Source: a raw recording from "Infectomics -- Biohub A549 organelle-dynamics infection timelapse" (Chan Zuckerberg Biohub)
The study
Live A549 human lung adenocarcinoma cells carrying fluorescent organelle reporters are imaged in 3D over time on Mantis, a combined label-free and light-sheet microscope, either uninfected or infected with Zika or Dengue virus. With this marker the archive holds 8 uninfected fields and 8 Zika fields.

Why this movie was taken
It is one field of many, collected to record organelle dynamics during infection; it was not chosen for what it shows and may be uneventful. Condition: Zika virus, MOI 5. Top panel: light-sheet fluorescence, green = G3BP1, a cytosolic protein that gathers in stress granules. A viral sensor (magenta) is listed, but this well shows only background there, so no channel reports which cells are infected. Bottom panel: label-free phase of the same field, one plane. 100 frames, 10 min apart, 15 h to 31.5 h after infection (taking the archive's 'hours post perturbation' as the first frame); 0.189 µm per pixel. Fluorescence is a projection that may not span the cells' whole depth, shown with gamma 0.7 and fixed contrast; the brightest parts can saturate. Bleaching, drift and focus are uncorrected. Other B2 fields may overlap this one.

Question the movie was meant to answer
How, if at all, do G3BP1 distribution and cell shape change over this period after Zika virus is added, compared with uninfected cells?

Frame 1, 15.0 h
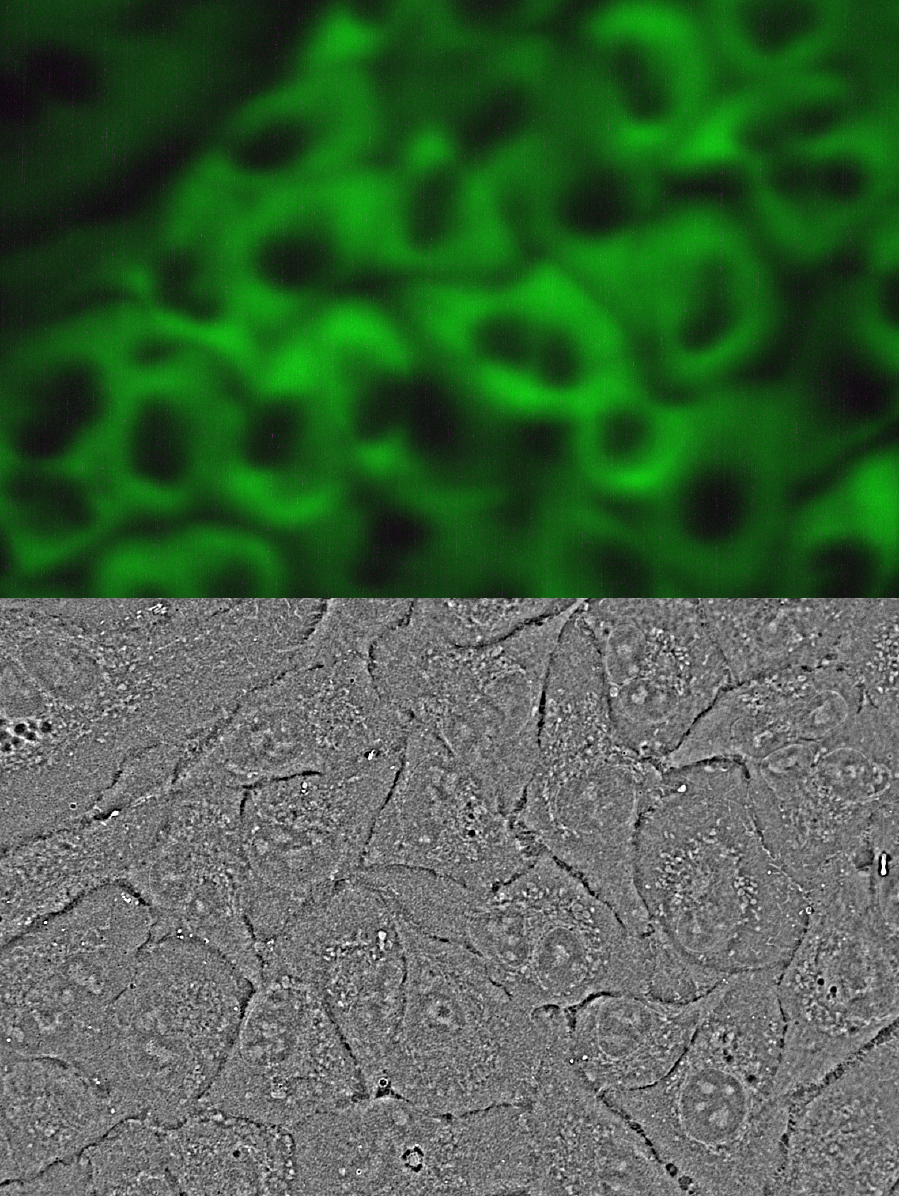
These A549 cells form a nearly closed epithelial sheet, and the tagged protein, G3BP1, is an RNA-binding protein that normally stays dissolved in the cytosol. When stress stalls translation, for example when viral double-stranded RNA activates PKR and eIF2α is phosphorylated, free mRNA accumulates and G3BP1 condenses with it into stress granules. Zika replicates on remodelled ER membranes near the nucleus, which hides much of its RNA, and in other work its proteins blunt granule assembly and bind G3BP1 (PMC6613768). The movie therefore asks whether G3BP1 condenses, stays diffuse or redistributes, and whether cells swell, round up or die.

At 15 h, G3BP1 fills the cytoplasm and is excluded from the nuclei, but the fluorescence is too blurred to tell whether any cell holds granules. Its level differs between neighbours, probably through uneven reporter expression and cell thickness. In phase, the cells are spread, with continuous borders and visible nucleoli; one appears binucleate, and several have granular organelles crowded around the nucleus. None is clearly rounding or blebbing. That could mean early infection, controlled infection or no infection in any given cell, and organelle crowding alone cannot separate these.

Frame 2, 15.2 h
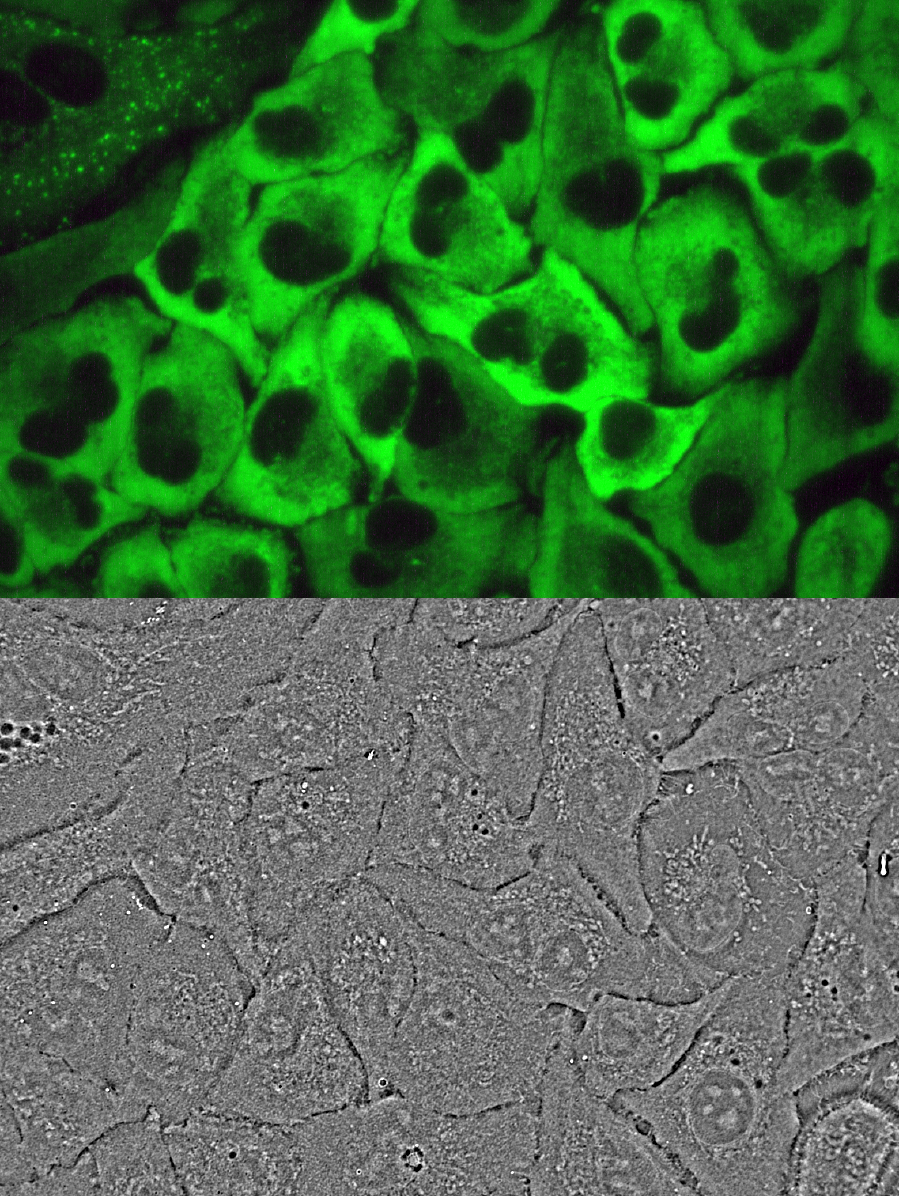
Most cells keep G3BP1 dissolved in the cytosol and out of their nuclei, so there is no field-wide stress-granule response. The fluorescence is now in focus, which explains its apparent rise since 15.0 h. One large, dim, apparently binucleate cell at the sheet's edge holds many small G3BP1 puncta throughout its cytoplasm. They may be stress granules, but reporter aggregates or autofluorescent vesicles are possible, and their onset was not seen.

Many nuclei are lobed or kidney-shaped, and several cells have a G3BP1-poor zone in the nuclear notch, where phase shows crowded organelles. Flavivirus-remodelled ER can indent nuclei this way, but Golgi and other organelles also exclude cytosol in uninfected cells.

A cell at the lower corner has contracted into an oval with a sharp phase rim and a gap around it. This is probably early rounding, either mitotic or from detachment; later frames should tell.

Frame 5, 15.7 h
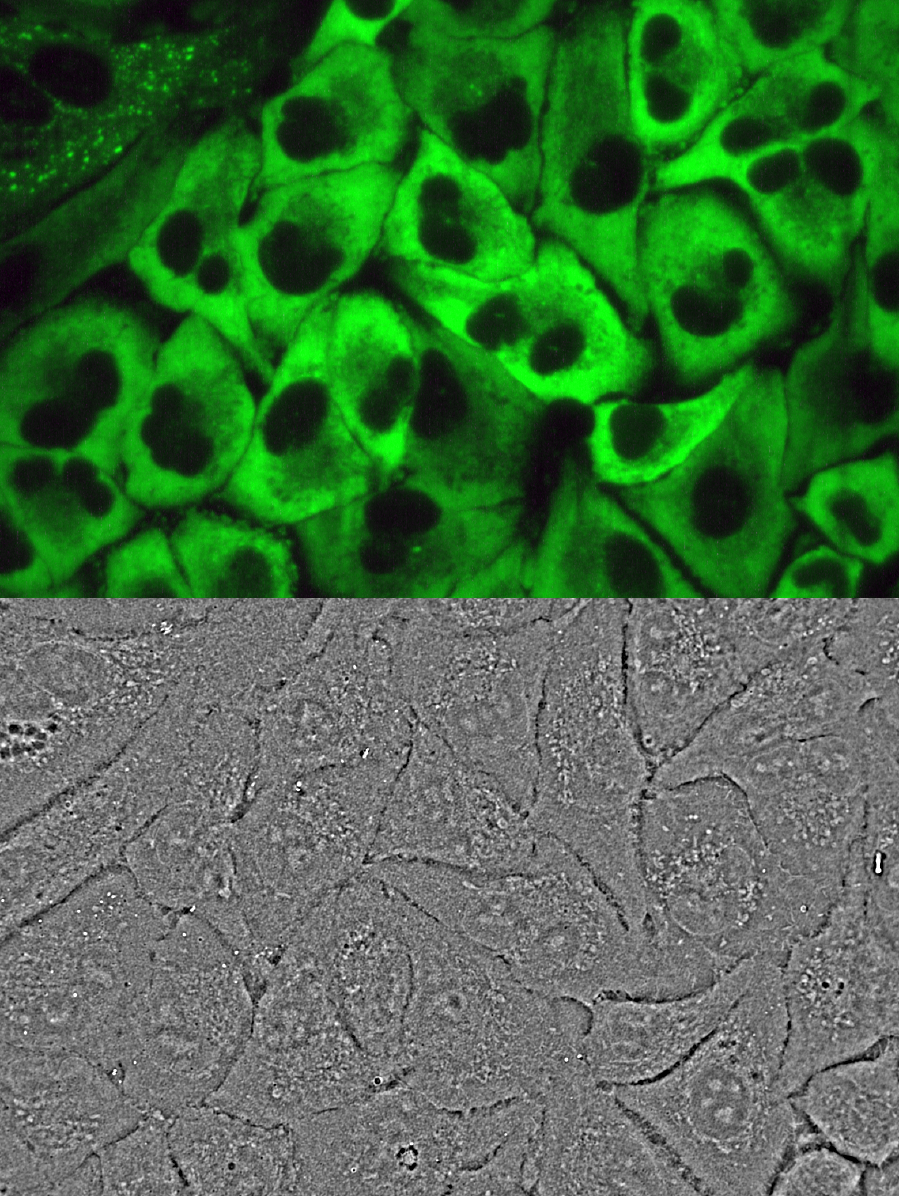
The cell at the lower corner was dividing, which settles the earlier choice between mitosis and detachment. At 15.2 h G3BP1 already filled its centre, as expected once the nuclear envelope has broken down. By 15.3 h an irregular G3BP1-poor band, probably the aligned chromosomes, crossed the middle. At 15.5 h two daughters were separating, with blebs over their outer surfaces, and by 15.7 h the blebs had gone, the daughters were flattening, and G3BP1 was shut out of their re-forming nuclei. Such short-lived blebbing is common in cytokinesis, when cortical tension is uneven, and here it was not death. This cell could still complete division, though that does not show it was uninfected.

G3BP1 stays mostly diffuse elsewhere. The large dim cell keeps its puncta, so they last at least half an hour, but persistence does not distinguish stress granules from aggregates or vesicles. A few faint perinuclear specks in other cells are too weak to call condensation.

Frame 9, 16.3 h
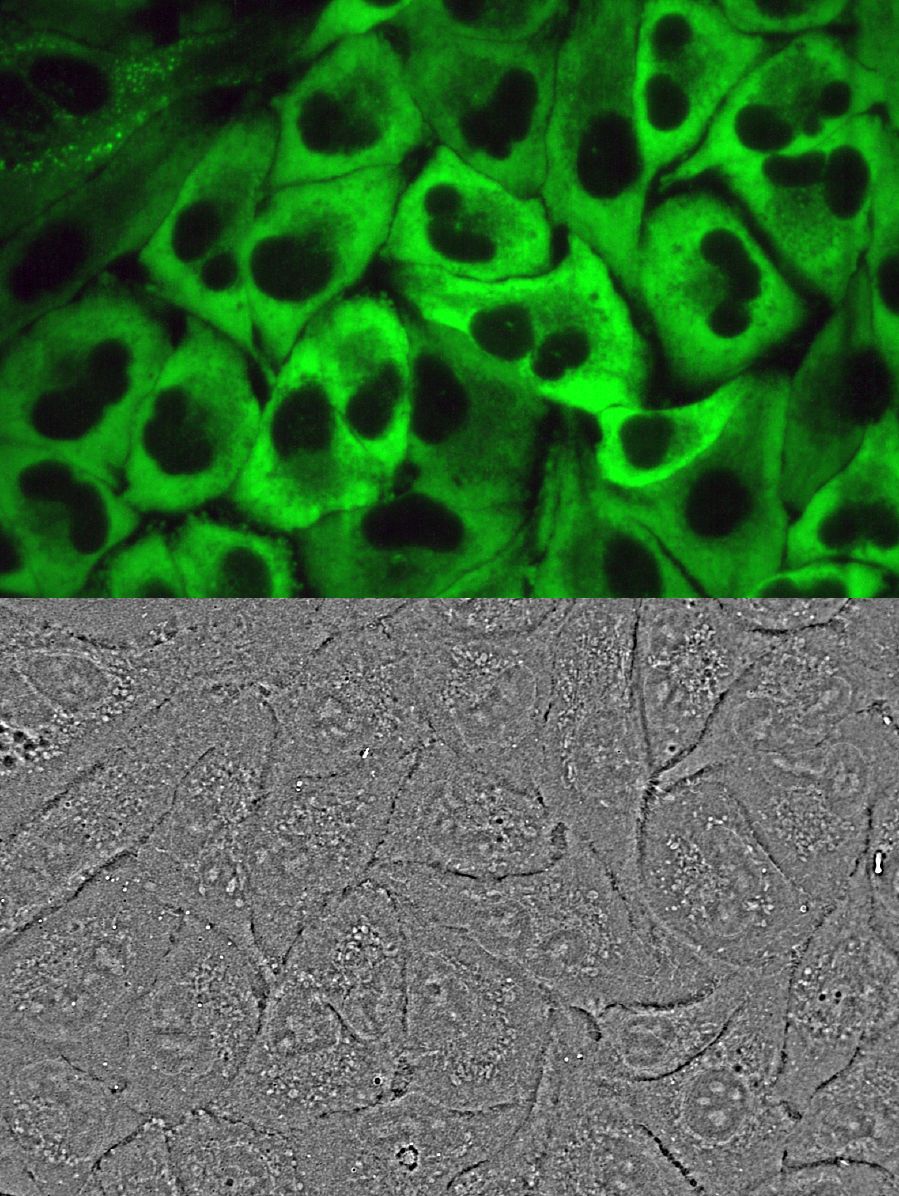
The sheet keeps remodelling without a field-wide stress-granule response: G3BP1 stays dissolved in the cytosol of nearly all cells, so there is no visible sign of widespread mRNA condensation. The large dim cell still carries puncta after more than an hour, but no neighbour clearly gains them.

The daughter at the lower corner is spreading back into the sheet, and its G3BP1-excluding nucleus grows from a narrow bar to a broad, lobed shape. This fits chromatin decondensation and nuclear import after mitosis, plus flattening.

Interphase nuclei also turn and change shape. In one cell, a large and a small lobe become a continuous C around a G3BP1-poor notch, so what looked like two bodies is probably one lobed nucleus. Cytoskeletal forces and crowded organelles could do this; the speed shows that nuclear shape alone is a poor sign of infection. A small gap opens between two central cells, probably through local edge retraction, but neither rounds up.

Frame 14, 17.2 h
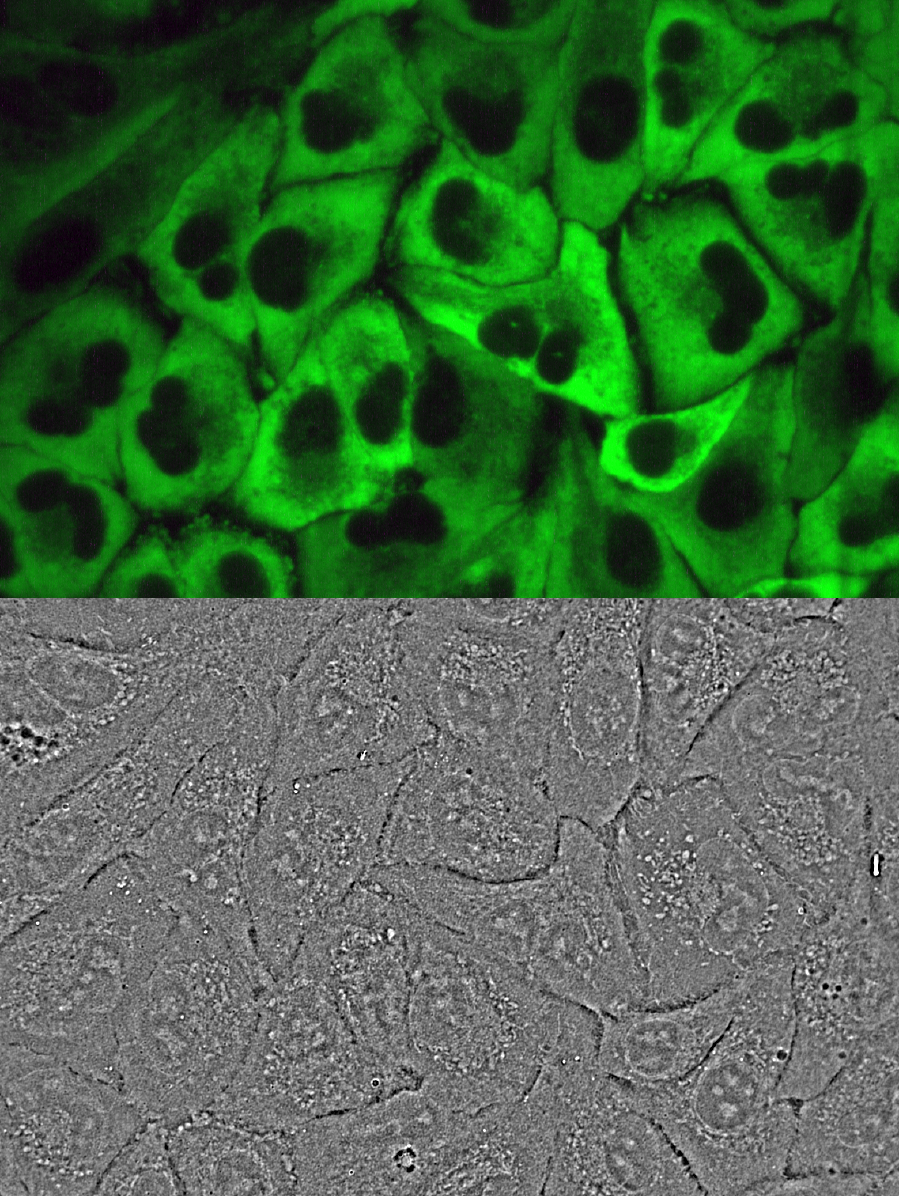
The sheet exchanges territory between neighbours while G3BP1 stays dissolved, so the cells are motile without showing condensation. The small gap between the two central cells closes by 16.5 h, fitting ordinary protrusion rather than lasting loss of adhesion. Between 17.0 and 17.2 h an elongated cell above them pulls in its long tail to a blunt end. The bright binucleate cell and its large lobed-nucleus neighbour take up the freed space, the latter gaining a new corner. The slow hold and sudden release suggest adhesions giving way under actomyosin tension, which uninfected A549 cells can also do.

The puncta in the large dim cell fade by 16.5 h and are no longer visible from 16.7 h, though phase still shows the cell in place. Dissolving granules would return G3BP1 to the cytosol, yet that cell's diffuse signal also falls. The thin cell, or its punctate layer, more likely left the sharply imaged depth, so disassembly and recovery from stress cannot be claimed.

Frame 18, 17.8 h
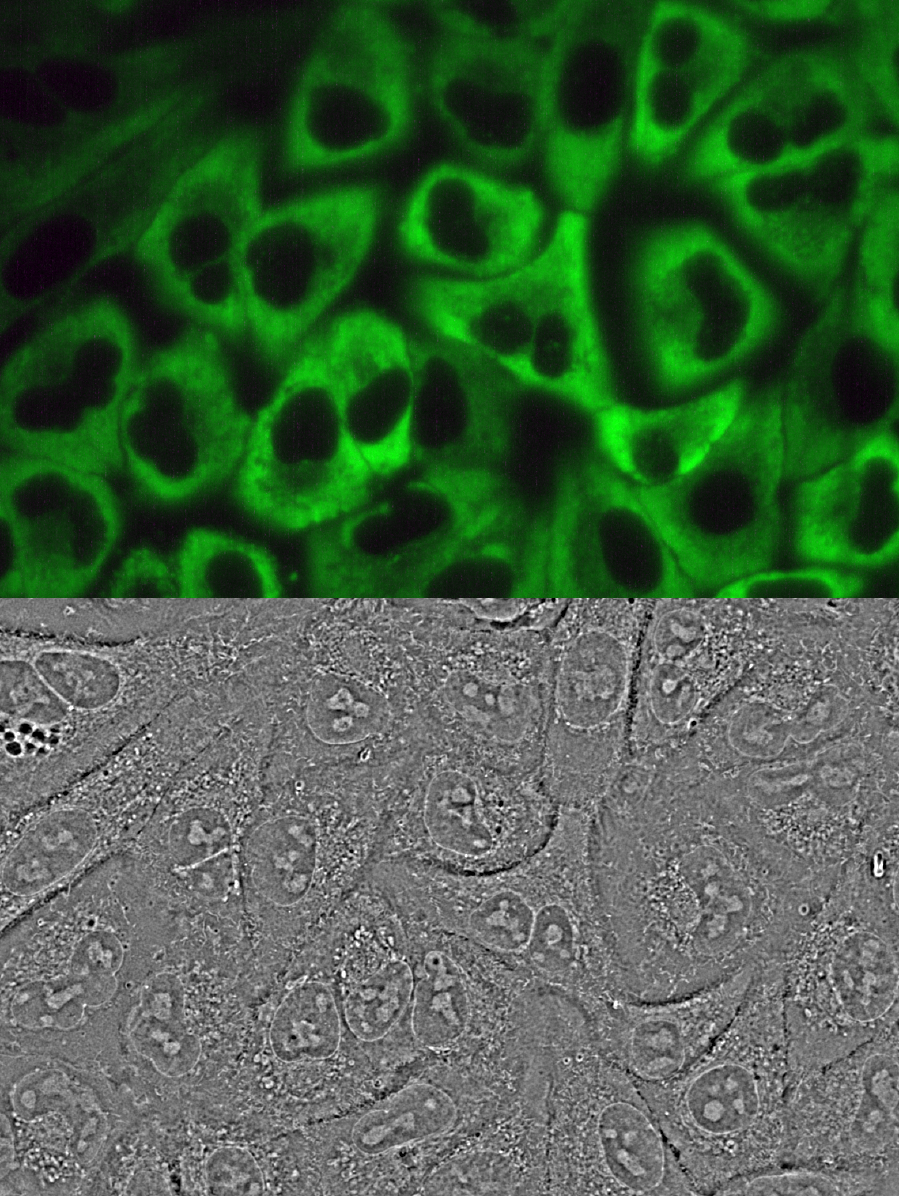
The cells keep G3BP1 dissolved in the cytosol and keep their contacts, so neither condensation nor collective contraction is visible. Between 17.7 and 17.8 h, cell bodies seem to shrink inside dark moats, most strikingly around the large lobed-nucleus cell, but phase still shows its cytoplasm spread to its neighbours. The focal plane has probably moved upward, above the thin lamellae and through the taller region around each nucleus, so the G3BP1 drop is not loss of protein or cell area.

This higher section shows smooth nuclear outlines and distinct nucleoli, with no obvious chromatin collapse or fragmentation. Some lobed nuclei have one continuous envelope, supporting the earlier reading of single, deformed nuclei, while the bright central cell truly has two. Each of those two nuclei carries a tiny, streak-like G3BP1 spot that has been there since 15.2 h. A cytoplasm-filled fold of the envelope is a likely cause; a nuclear reporter focus is possible, but cytoplasmic stress granules would not normally sit there.

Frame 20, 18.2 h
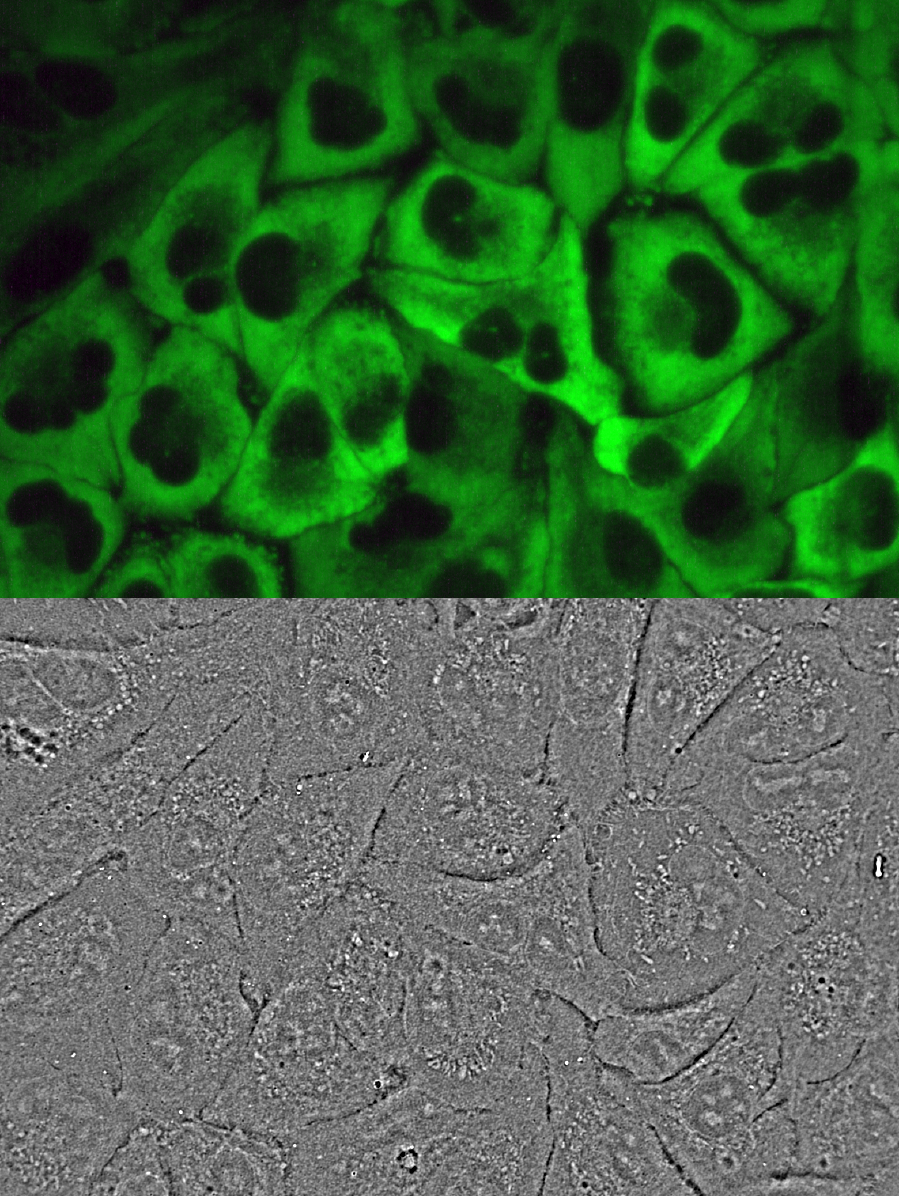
The cells still hold G3BP1 dissolved in their cytosol and keep their contacts. By 18.0 h G3BP1 again reaches most cell borders and the wide dark moats have shrunk to narrow seams. Whole cells could hardly re-spread together within ten minutes, so this supports the earlier reading of a focal shift, now reversed. A thin dark rim remains around the large lobed-nucleus cell, where its margin may be very thin or locally separated.

That cell's nuclear notch holds a rounded zone with less G3BP1, next to crowded organelles in phase. A Golgi or centrosomal cluster, or virus-remodelled ER, could displace cytosol there. A dim cell near the lower edge does the opposite: it gathers G3BP1 into one compact bright patch beside its nucleus. This is local accumulation without separate puncta, and its cause is not shown.

The streaks in the central cell's paired nuclei persist through the change in depth, and a similar spot sits at a neighbour's nuclear notch. This modestly favours cytoplasm-filled envelope folds, though nuclear foci remain possible. Bright beads at a few cell edges look more like retraction remnants or small blebs than stress granules.

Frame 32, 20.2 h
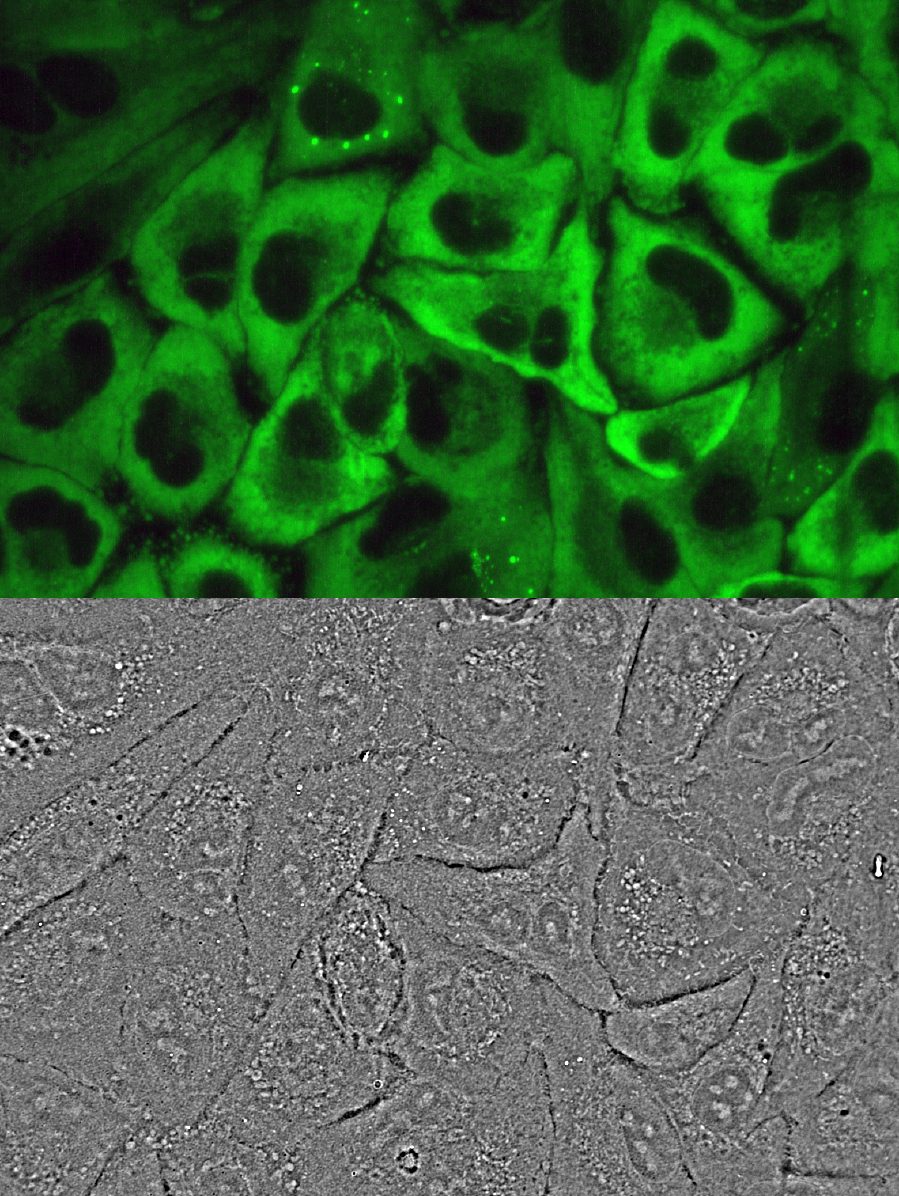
Individual A549 cells now begin to condense G3BP1, one at a time and abruptly. The cell at the top of the sheet changes first: it has no clear puncta at 18.7 h and many around its nucleus ten minutes later, while its diffuse signal drops; they persist to 20.2 h, when several are larger. In the dim cell near the lower edge, the compact G3BP1 patch beside the nucleus breaks into beads by 19.5 h. A dim cell on the right goes from none at 20.0 h to many at 20.2 h. Their neighbours stay diffuse, so focus alone is unlikely to explain this. The best reading is stress-granule assembly, probably because viral RNA trips PKR in some cells before others, though no channel shows which are infected. Granules may not account for all the diffuse loss; cell thinning or reduced synthesis could contribute. Phase still shows the first cell's nucleus intact and no rounding.

Separately, an oval cell left of centre fills with coarse organelles by 19.8 h and by 20.2 h has a chain of dark bodies along its margin. Its outline hardly shrinks, so swelling vacuoles or local gaps fit better than rounding.

